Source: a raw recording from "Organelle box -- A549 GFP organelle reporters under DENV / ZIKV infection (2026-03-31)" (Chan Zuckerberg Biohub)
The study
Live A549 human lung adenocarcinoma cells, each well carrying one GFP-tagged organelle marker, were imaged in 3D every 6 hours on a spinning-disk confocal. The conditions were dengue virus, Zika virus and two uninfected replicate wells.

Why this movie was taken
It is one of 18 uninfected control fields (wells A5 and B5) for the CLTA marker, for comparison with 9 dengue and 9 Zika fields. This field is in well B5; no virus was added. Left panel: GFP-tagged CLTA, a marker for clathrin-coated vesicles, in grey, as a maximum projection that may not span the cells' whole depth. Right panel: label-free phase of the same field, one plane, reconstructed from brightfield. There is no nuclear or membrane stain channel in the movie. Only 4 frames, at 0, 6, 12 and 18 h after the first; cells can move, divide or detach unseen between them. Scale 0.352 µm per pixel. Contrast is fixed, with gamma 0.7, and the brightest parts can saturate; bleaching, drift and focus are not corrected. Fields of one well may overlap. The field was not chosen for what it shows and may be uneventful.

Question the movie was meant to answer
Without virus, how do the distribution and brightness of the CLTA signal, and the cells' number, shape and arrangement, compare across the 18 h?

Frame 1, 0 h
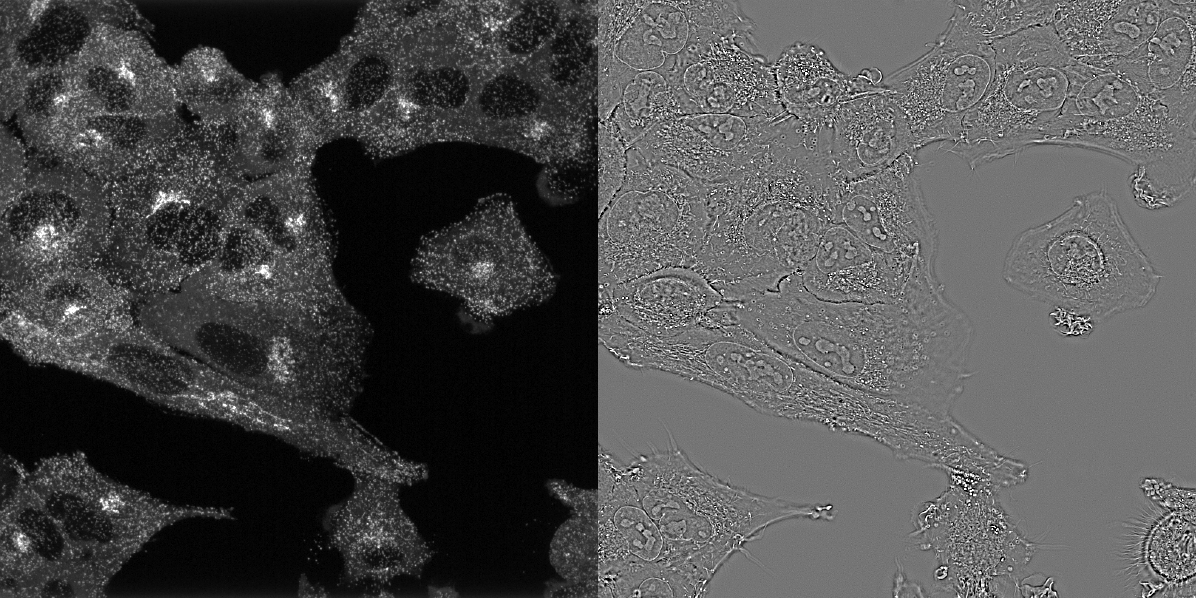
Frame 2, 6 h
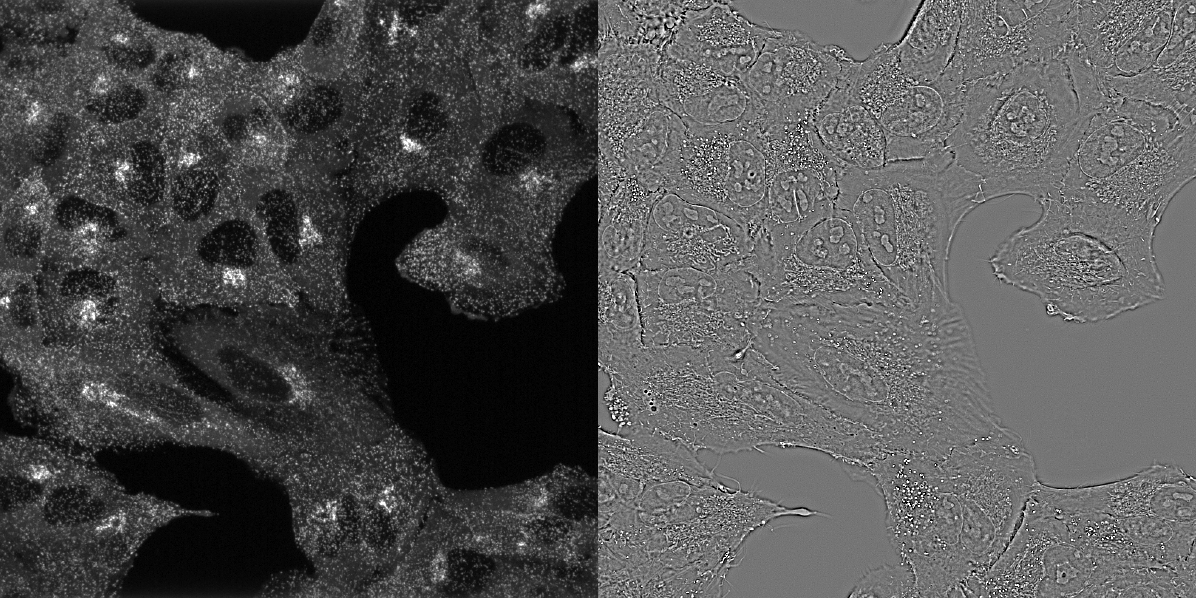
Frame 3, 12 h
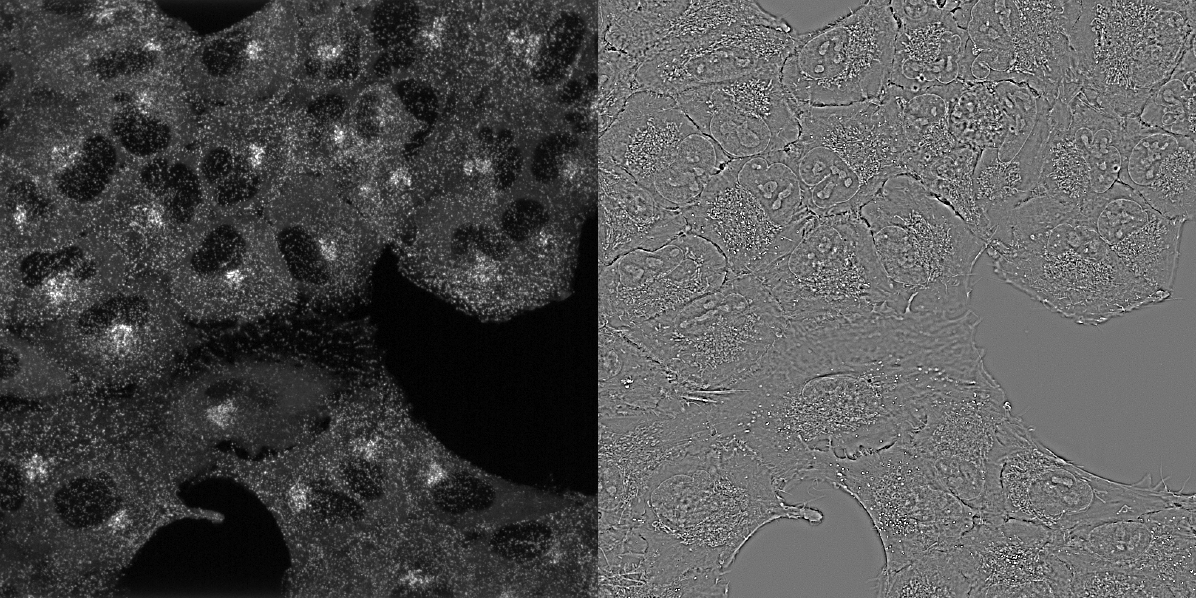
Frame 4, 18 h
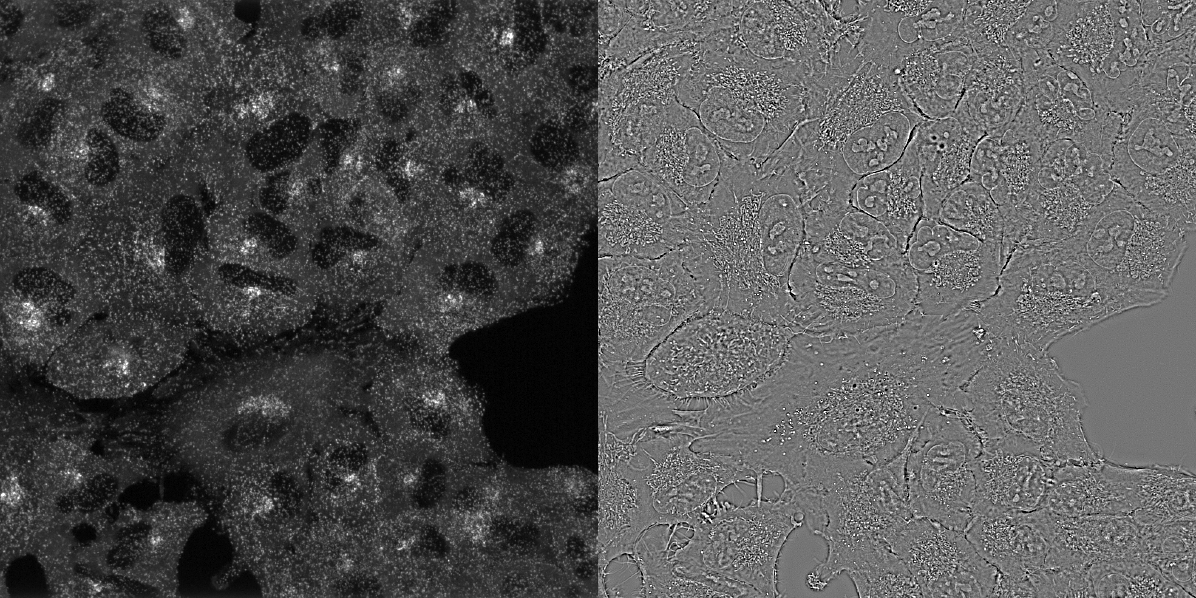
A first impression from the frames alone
Clathrin puncta line up in rows on a clathrin-poor lamella that stays thin as neighbours close in. Seen: at 0 h this cell's lamella holds a fairly even diffuse CLTA pool with scattered faint puncta. By 6 h short rows or radial dashes appear at its free edge. At 12 h a dark band surrounds a diffuse-bright centre, and its puncta form short, roughly parallel rows where phase shows ridges. The dark band and rows are still recognisable at 18 h, when neighbours border much of it. Known: clathrin structures can associate with substrate adhesions and actin bundles in other cells. Inference: cytosol and organelles have retreated from an actin-ribbed lamella, while coats form or persist only along the ribs. The loss of diffuse signal alone could be thinning. The alignment needs an added constraint, such as ridged membrane, adhesions or long-lived clathrin lattices.

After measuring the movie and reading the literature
Clathrin spots favour ridges of one flat cell
In one unusually flat, uninfected lung cancer cell, most clathrin spots on its thin outer sheet sit on fine ridges that a label-free image shows separately, but whether the ridges hold the spots or are simply where the cell is thick enough to contain them is untested.

The claim needs a plain membrane or cytosol marker, and coat lifetimes, to separate 'coats held on ribs' from 'coats wherever the cell is thick enough'. Neither exists here, so the mechanism is untested. What can be checked is position, in one cell.

That cell is a broad, uninfected A549 cell at the sheet margin. At 6 h short dashes of clathrin puncta point inward from its free edge, at 12 h a dark band carries many short rows, and at 18 h a ribbed remnant with streaks persists. Phase shows smooth ridges there. In 3 of 3 frames puncta favour the ridges: 34.9 vs 5.2, 42.0 vs 2.0 and 33.7 vs 4.9 per 1,000 pixels for ridge vs valley. The edge at 0 h shows none of this. Sliding the phase map removes the match, and the panels register to about one pixel.

Several results narrow this. Rows of puncta alone beat shuffling only at 12 h; 6 h is borderline and 18 h fails. Reconstructed puncta are never more directional than shuffled ones. One packed-cell control at 12 h has a ridge bias close to the lamella at 6 h (39.9 vs 8.4), and two controls exceed an intensity-weighted null. The lower-left rows of the 18 h frame are weak. At 18 h the band is no dimmer than the 0 h edge.

Diffuse CLTA follows the same ridges, so corrugation of a thin sheet explains at least part. Puncta are biased beyond the local spot-free signal in all three frames, which leaves room for adhesion, actin or curvature. But blur fills the valleys, folds add membrane, and the maximum projection gives tall ribs more planes in which to show a spot and may miss low planes. These could inflate the bias; I do not think they create the ridges. Continuity of the cell across 6 h gaps is inferred.

The strong pattern appears in 0 of 5 other movies. A dengue-well field shows a weaker version in two lamellae at 6 h, and a Zika-well edge is marginal. Comparable ribbed sheets are few, and no virus effect can be read from this.

The nearest paper opened shows clathrin structures accumulating along fibroblast tracks under cancer cells. Plaques, by contrast, overlap little with basal stress fibres. What is left as new is modest: ridge-biased puncta on a cell's own lamella, seen in one cell. The dataset record reports nothing on it.

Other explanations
1. Thin, corrugated sheet: vesicles lie where there is cytoplasm, and folds carry more membrane per pixel. For: diffuse signal follows the same ridges; the dimmest tenth of the 12 h band is at 1.2 against background 0.93; packed controls show some bias. Against: puncta bias exceeds diffuse bias, with the blur caveat. About 0.55; the leading reading.

2. Adhesion- or actin-bound or long-lived flat clathrin along ribs. For: strong bias and a precedent on linear substrate features. Against: plaques overlap little with basal stress fibres; reticular adhesions need no stress fibres; lifetimes unknown. About 0.25.

3. Substrate tracks or matrix from other cells. For: reported in other cancer cells. Against: none visible on bare substrate beside the cell, though phase might not show them. About 0.05.

4. Overlapping lamellae or folds from neighbours. Possible at 12-18 h, less likely at the free edge at 6 h. About 0.1.

5. Artefact. Misregistration, camera direction, chance and saturation (at most 0.09% of pixels) are made unlikely by checks. The maximum projection merges upper and lower membranes and gives taller ribs more planes in which to show a spot; if it misses the lowest planes, valley coats would be lost. This could inflate the ridge bias but would not by itself make dots into a pattern matching phase unless the ribs are real. Phase may partly see the same vesicles. About 0.05 that artefact makes the whole pattern.

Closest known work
Nearest: PMC10431708 (opened, passages): clathrin-coated structures of MDA-MB-231 and HCT116 cells accumulate along tubular tracks left by fibroblasts and, as cited there, along collagen fibres, with longer lifetime and higher nucleation on tracks in MDA-MB-231. Same: clathrin structures lined along a linear feature. Different: an external feature, and dynamics were measured. Left as new: ridge-biased puncta on a cell's own lamella, in one cell, without mechanism.

PMC13522860 (opened, passages): review; tubular clathrin/AP-2 lattices along collagen fibres. Same difference.

PMC5511353 (opened, passages): plaques overlap little with basal stress fibres; against a simple stress-fibre reading.

PMC10225744 (opened, passages): flat clathrin lattices with alphavbeta5 adhesions, not connected to stress fibres; inhibited by active alpha5beta1 at fibrillar adhesions.

PMC10920918 (opened, passages): focal adhesions can convert into clathrin-plaque adhesions or retraction fibres.

PMC2868873 (opened, passages): passages found say nothing on rows.

PMC8570598: requested, not available. PMC4505496 (abstract opening only): epsin assembles clathrin preferentially on highly curved membrane, in vitro.

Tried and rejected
Puncta-pair alignment with no reference direction: not significant at 6 h (p=0.26) or 18 h (p=0.23), only at 12 h (p=0.014-0.04). One packed control at 12 h was also aligned there on 9 pairs (p=0.008-0.014), but not with more puncta (p=0.83). Registration by cell masks suggested (-1 to -2,-6) px at 6-18 h with a score gain under 0.5 points of percent; cross-correlation peaks at (0,1) instead, so it was dropped. A check returned no output and was rerun. Tile scan of 18,049 overlapping tiles in six movies: CLTA-phase correlation is slightly higher in dim tiles, and in the main movie (0.13 vs 0.05-0.07 for median 6-10). Thin ridge-coherent tiles: 32 in main, 1-6 in each other movie; several of those viewed were cell edges.

